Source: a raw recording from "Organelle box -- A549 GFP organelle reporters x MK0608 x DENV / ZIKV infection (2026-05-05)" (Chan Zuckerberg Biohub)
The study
Live A549 human lung adenocarcinoma cells carrying one GFP organelle marker and one mCherry virus reporter are imaged in 3D on a spinning-disk confocal, with or without dengue or Zika virus, and with the antiviral MK-0608 or its solvent DMSO.

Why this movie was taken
It is one of 16 fields of well G2, the uninfected DMSO control for this marker; other wells have uninfected cells with 30 uM MK-0608, or Zika virus with DMSO. Top left: GFP-tagged G3BP1, a marker for stress granules. Top right: label-free phase, one plane. Bottom left: mCherry pAL17, a ZIKV translocation sensor; from general knowledge, such sensors are anchored in the endoplasmic reticulum and move into the nucleus once cut by the viral protease. Bottom right: merge, GFP green, mCherry magenta. Four frames, at 0, 6, 12 and 18 h after the first; 0.353 µm per pixel. GFP is a maximum projection that may not span the whole cell depth. Fluorescence is shown at gamma 0.7 with fixed contrast, and the brightest parts can saturate. Bleaching, drift and focus are uncorrected. Cells can move, divide or detach unseen between frames, and fields of one well may overlap. Nobody chose this field for what it shows.

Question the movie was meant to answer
Without virus or antiviral, how are G3BP1 and the sensor distributed in the cells, and does this or the cells themselves change over 18 h?

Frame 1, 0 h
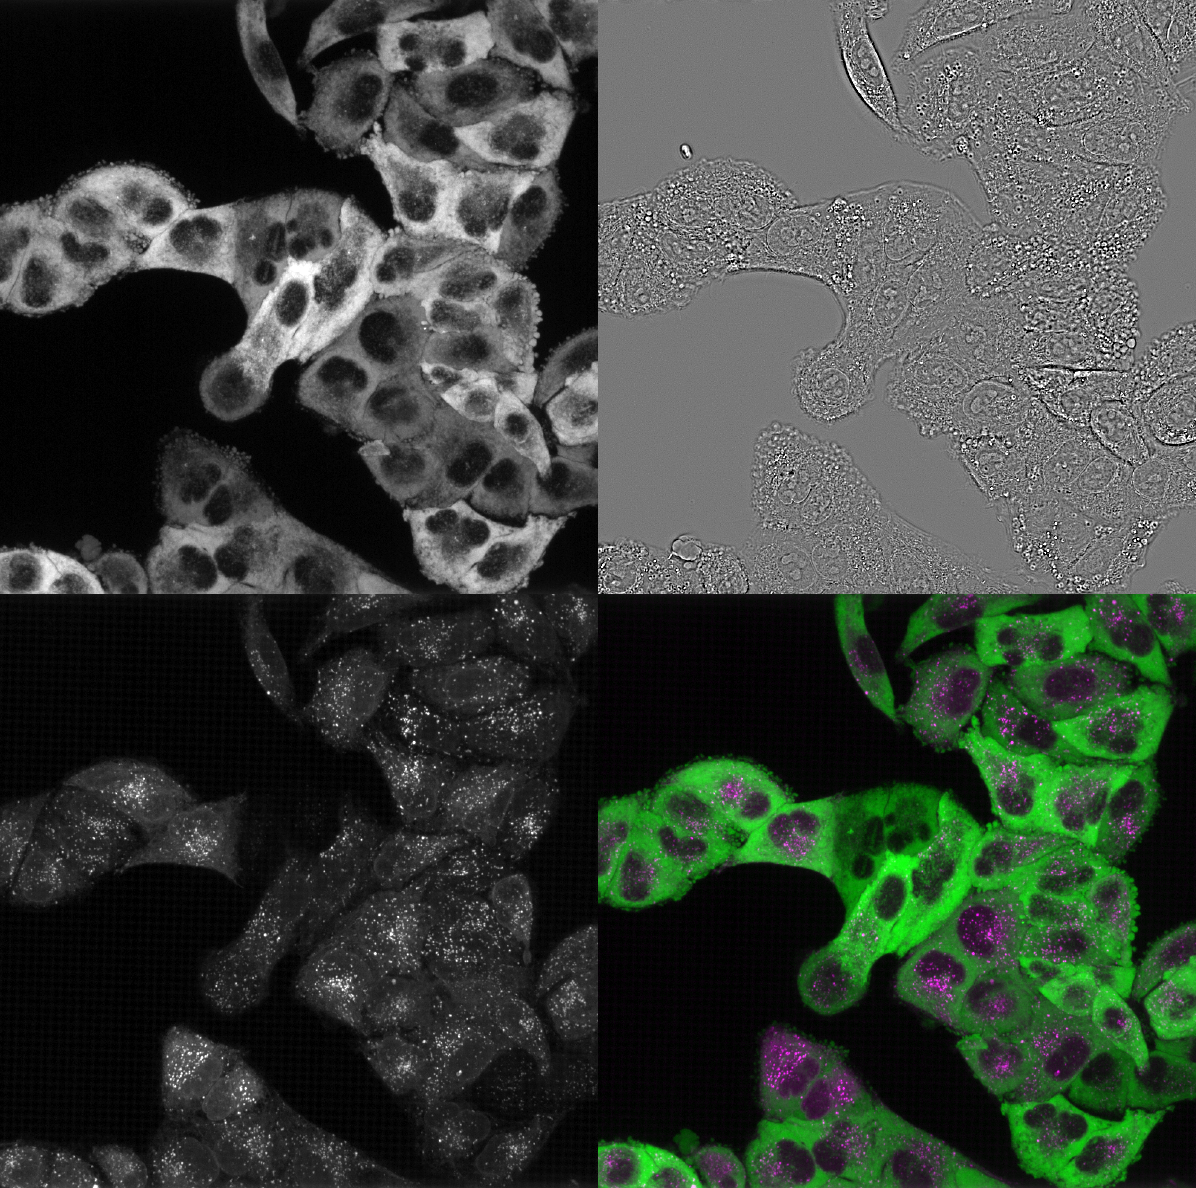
These A549 cells, derived from lung epithelium, are resting as a cohesive but incomplete sheet, with free edges facing bare substrate. G3BP1 is an RNA-binding protein that normally stays dispersed in the cytosol. When stress stalls translation and releases mRNA from ribosomes, it condenses with that RNA into stress granules (PMC10824102). Here it is diffuse in the cytoplasm and largely excluded from nuclei, with no clear stress granules, so most cells are probably translating without acute stress. Its level differs several-fold between neighbours, most likely reflecting unequal transgene expression.

The sensor should stay tethered to the ER until Zika protease frees its mCherry for nuclear entry. It forms a cytoplasmic haze, thin rims around many nuclei, as expected where ER is continuous with the nuclear envelope, and many bright puncta, often clustered beside or over nuclei. The haze is already about as strong over a typical nucleus as around it, but no nucleus stands out as filled. The puncta do not coincide with G3BP1 condensates; they may be lysosomes, where mCherry can stay fluorescent (PMC3931630), or sensor aggregates. Two adjoining G3BP1-dim cells in the bridge between patches have almost no sensor, and another sensor-poor pair lies in the lower right-hand sheet, so reporter expression is uneven too.

Several cells have lobed or multiple nuclear profiles, and many free margins carry small bumps or blebs. Without virus, the next 18 h test whether growth, crowding or repeated imaging alone alters either reporter.

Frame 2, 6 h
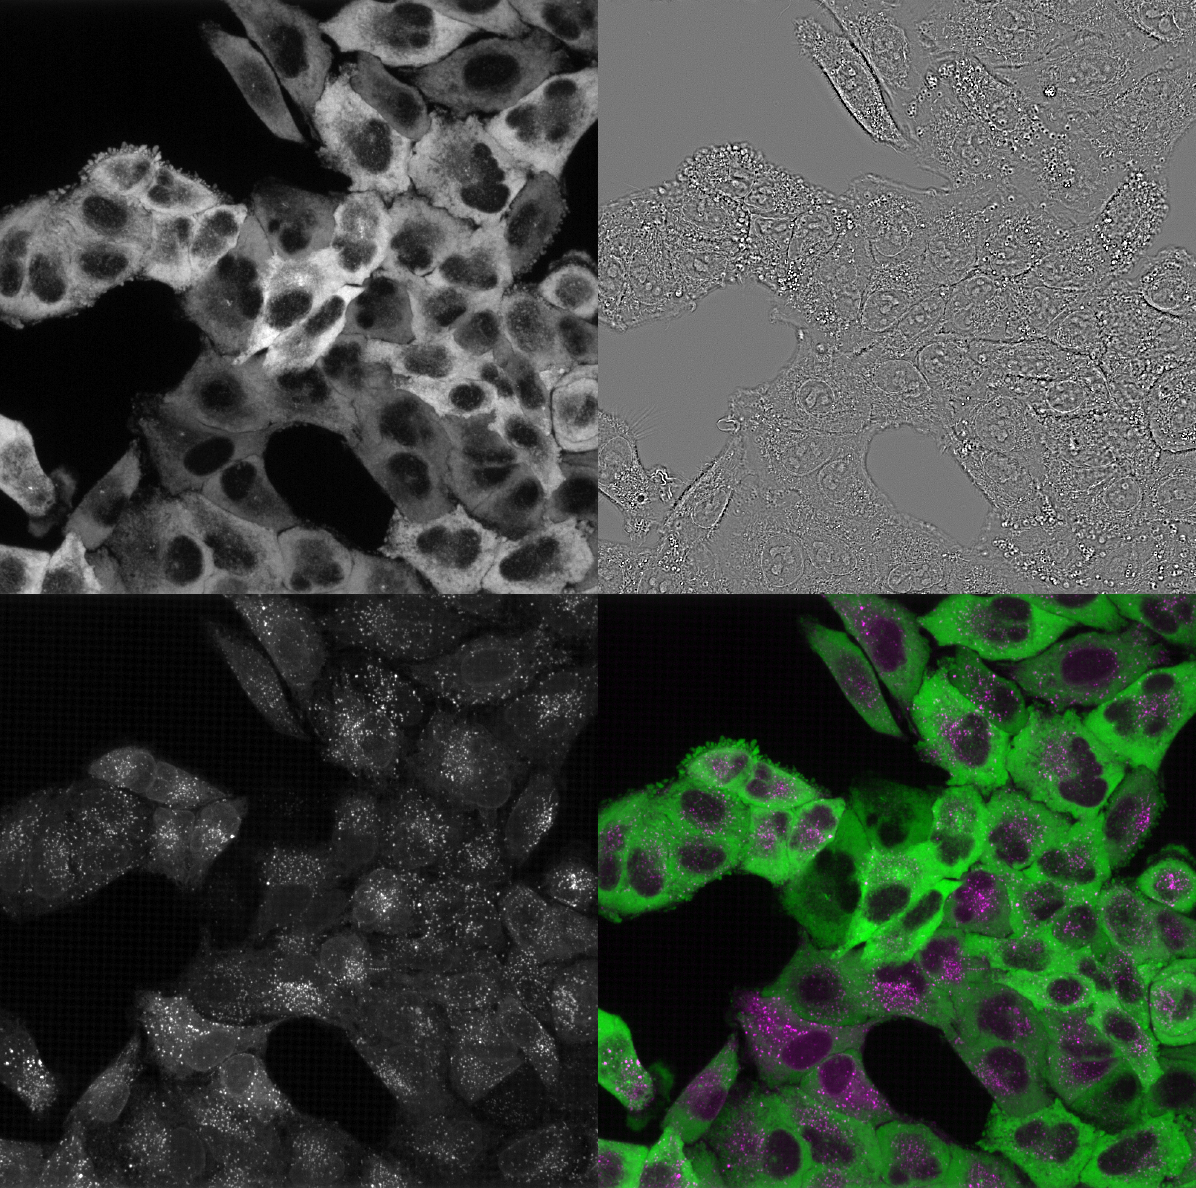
The sheet is closing its gaps, most likely through spreading and collective migration of cells at the free edges. The lower patch has joined the central cells, enclosing a cell-free hole of about 1,200 µm². Its sensor-rich, G3BP1-dim apex cells now lie flattened in this new bridge with fewer blebs, whereas the left patch's upper margin bears more finger-like protrusions. The left patch and the lone cell above moved little, so stage shift does not explain the closure.

Proliferation probably contributes as well. In the left patch, the sensor-rich cell that joined it to the bridge had one nucleus at 0 h; its place now holds two small, closely apposed cells with similar sensor levels, as expected of daughters. The sensor-rich dome cell above it is likewise now two, although it may have been dividing or binucleate before. Neither division was caught.

G3BP1 remains diffuse and largely nucleus-excluded. Sparse specks in a few cells fall short of a stress-granule response, so remodelling proceeds without detectable translational stress. The sensor remains haze and puncta without filling nuclei, as expected without viral protease.

The two sensor-poor cells have drawn apart: one stays at the upper edge of the bridge, while the other now faces the gap beneath the left patch, showing that neighbours rearrange as the edge advances.

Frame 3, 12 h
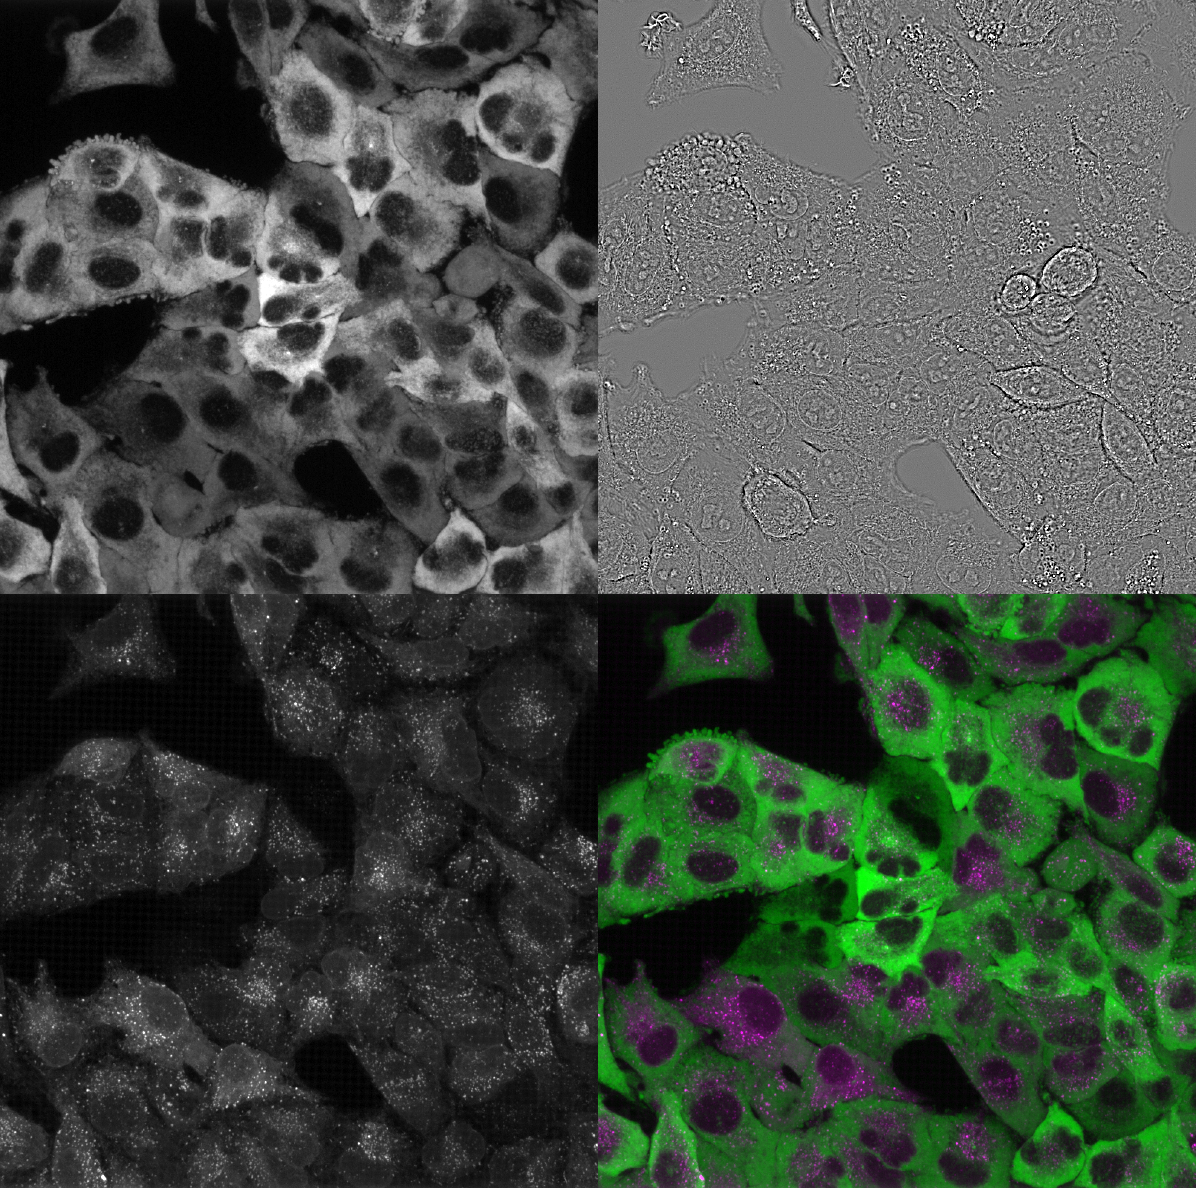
The sheet keeps filling in, probably by both migration and proliferation. The enclosed hole has shrunk to less than half its 6 h area, and cells have narrowed the larger gap beneath the left patch. The spindle-shaped cell above has largely left its former place, while a flat cell now stands alone on the substrate above the left patch; whether it is the same cell cannot be told. At least two cells have rounded up, one in the right-hand sheet and one near the lower bridge, and G3BP1 fills each without a clear nuclear shadow. This is expected when the nuclear envelope breaks down in mitosis, though no metaphase plate is visible and detachment or death could also round cells. Two smaller rounded bodies touch the right-hand one in phase; they could be a recently divided pair or dying cells. The sensor-poor, G3BP1-dim group in the bridge now appears to number three. The lower pair, with lobed nuclei, may be daughters of one 6 h cell, which would explain their shared low expression.

G3BP1 elsewhere stays diffuse, with only fine grains near some nuclei, so stress granules have not assembled as density rises. The sensor remains puncta plus haze. Sensor-rich cells in the bridge have hazy nuclei, much as at 6 h, so nothing suggests new cleavage and translocation.

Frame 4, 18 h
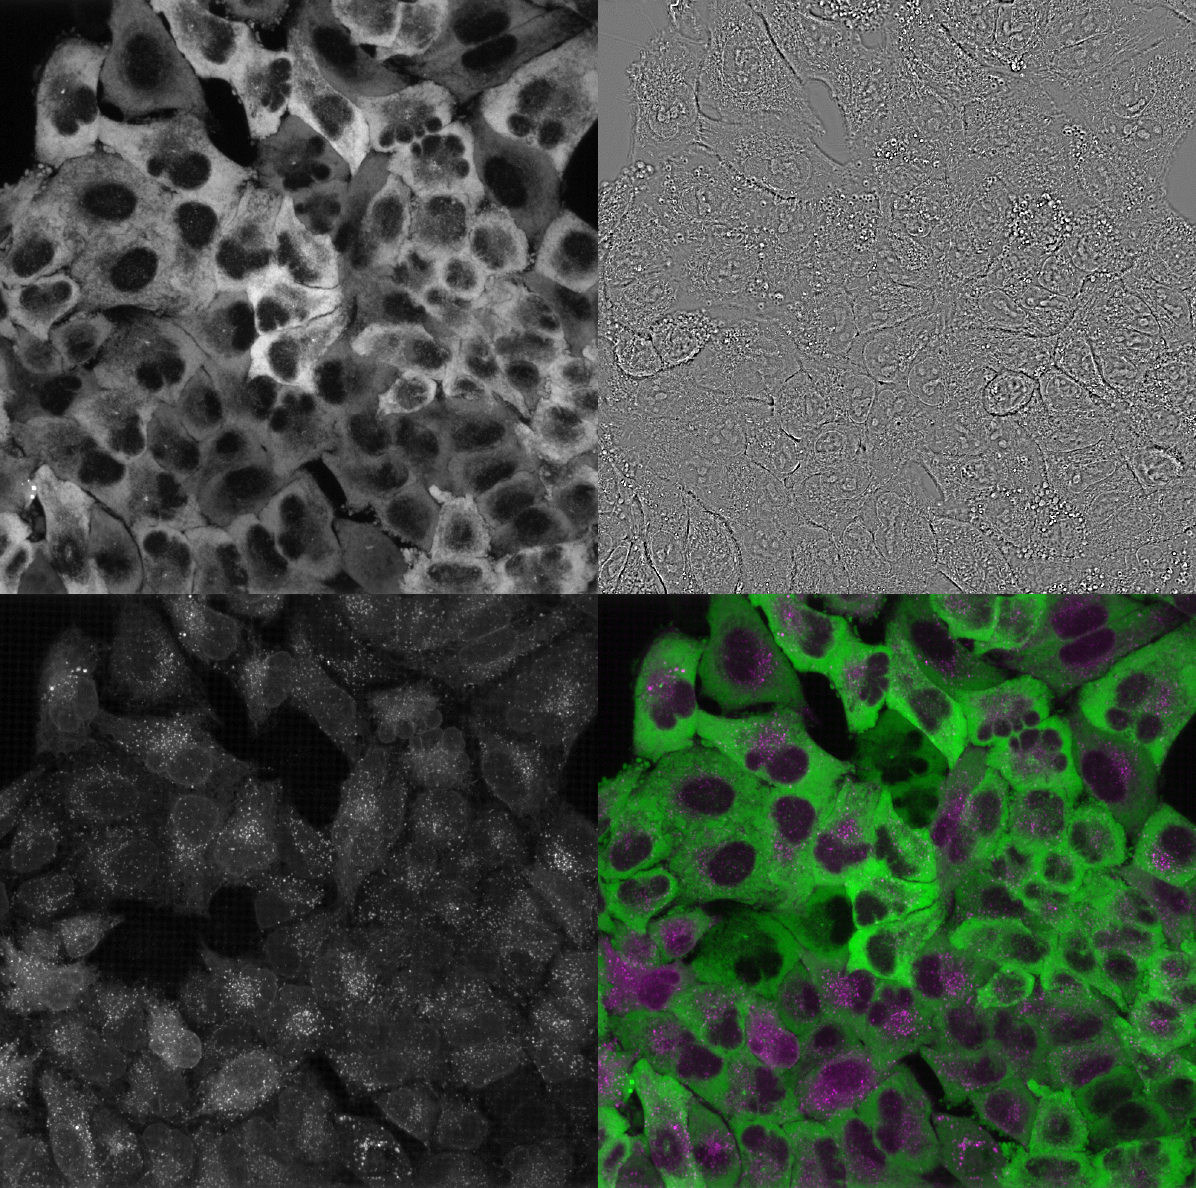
The sheet has become nearly confluent, with cells over more than nine-tenths of the field: cells from the left patch and the bridge have filled the large gap between them, the flat cell that stood alone at 12 h now touches neighbours, and the enclosed hole is a narrow slit of about 100 µm². Blebs and protrusions are fewer where free margins became cell contacts. Both 12 h rounded cells are gone, and smaller cells with distinct nuclei crowd the right-hand site, favouring completed mitosis there, though the division itself went unseen. Near the closed gap, two rounded cells are pressed flush together, each with a nucleus, perhaps another recent division. The sensor-poor group in the bridge now numbers about four: the upper cell's place holds two, probably its daughters. Several of these cells have lobed nuclei, but so did their likely forebears at 0 h, so the shape need not come from a faulty division during filming.

G3BP1 stays diffuse apart from sparse specks, brightest in one cell beside a residual gap, so crowding has not triggered widespread stress granules. Sensor puncta persist, and the haze over a typical nucleus still about equals that around it, as at 0 h. At least one small sensor-rich cell has mCherry over its nucleus as strong as its bright cytoplasm, while other sensor-rich nuclei remain dimmer than theirs. High expression, overlying ER or some untethered reporter could produce this, a background that infected wells must exceed.

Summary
A549 cells grow as a cohesive epithelial sheet that spreads into bare substrate, while G3BP1 stays ready in the cytosol to condense with mRNA if translation stalls. At 0 h separate patches had blebbed free margins. By 6 h spreading and probably collective migration had joined the lower and central cells around a hole, and at least one cell in the left patch had probably divided. At 12 h the hole was less than half as large and at least two cells had rounded, probably for mitosis. At 18 h the sheet was nearly confluent and the hole was a slit; cell cover had risen from about 60% to 92% of the field. Smaller cells crowded the right-hand site, so proliferation probably helped fill the sheet, although no division was caught in progress. G3BP1 remained diffuse and largely nucleus-excluded in interphase cells, with only sparse specks, so neither crowding nor imaging provoked an evident stress response at the sampled times. The sensor, normally held at the ER, remained as haze, nuclear rims and puncta, and its haze over nuclei was present from the start.

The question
The movie largely answers the question. All four frames show diffuse cytoplasmic G3BP1 without widespread stress granules, and levels that vary between neighbours; granules that formed and dissolved between frames would be missed. The same measurement finds about 14 to 21 bright G3BP1 foci per 10,000 µm² here, against about 90 to 120 at 12 and 18 h in one Zika-infected field. The sensor is punctate and hazy throughout. Its haze over nuclei stays close to that around them (median ratio 0.98 at 0 h, 1.02 at 18 h), whereas in the infected field this ratio rises from 0.98 to about 2, with many nuclei filled. Thus the uninfected sensor shows no population-wide translocation, although a little free reporter in some nuclei cannot be excluded. The cells themselves change clearly: they close gaps, become denser and lose free margins. Puncta become about one-sixth sparser per cell area, similarly in one other field of this well, but bleaching and changing cell shape are uncorrected, so this cannot be read as turnover.

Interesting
1. Nuclear-area mCherry occurs without virus, already at 0 h, over nuclei that exclude G3BP1. Sensor in the nuclear envelope, seen as rims, would add such signal without any in the nuclear interior; leaky untethering or saturated ER anchoring could add more. In related ER-anchored reporters, an inactive protease leaves the signal at the ER (PMC12336820). Confidence is high for the signal, low for the cause. Single z-sections, a cleavage-site mutant and blots for cleaved reporter would test it.

2. Many nuclei look lobed or fragmented. Because some were so at 0 h, they need not arise during imaging; segregation errors, failed cytokinesis or fusion are possible. Confidence is high where a sensor-labelled rim traces the lobes, lower where only the G3BP1 shadow shows them, and low for the origin. Tracking labelled histone every few minutes, with unimaged and parental controls, would separate these.

3. A sensor-poor, G3BP1-dim group in the bridge grows from two cells to about four, suggesting inherited low expression from silencing, transgene loss or integration differences. Another sensor-poor pair at 0 h shows that the trait is not unique to this group. Confidence in shared lineage is moderate. Denser tracking, then sorting low cells and measuring transgene copies and transcripts, would test it.

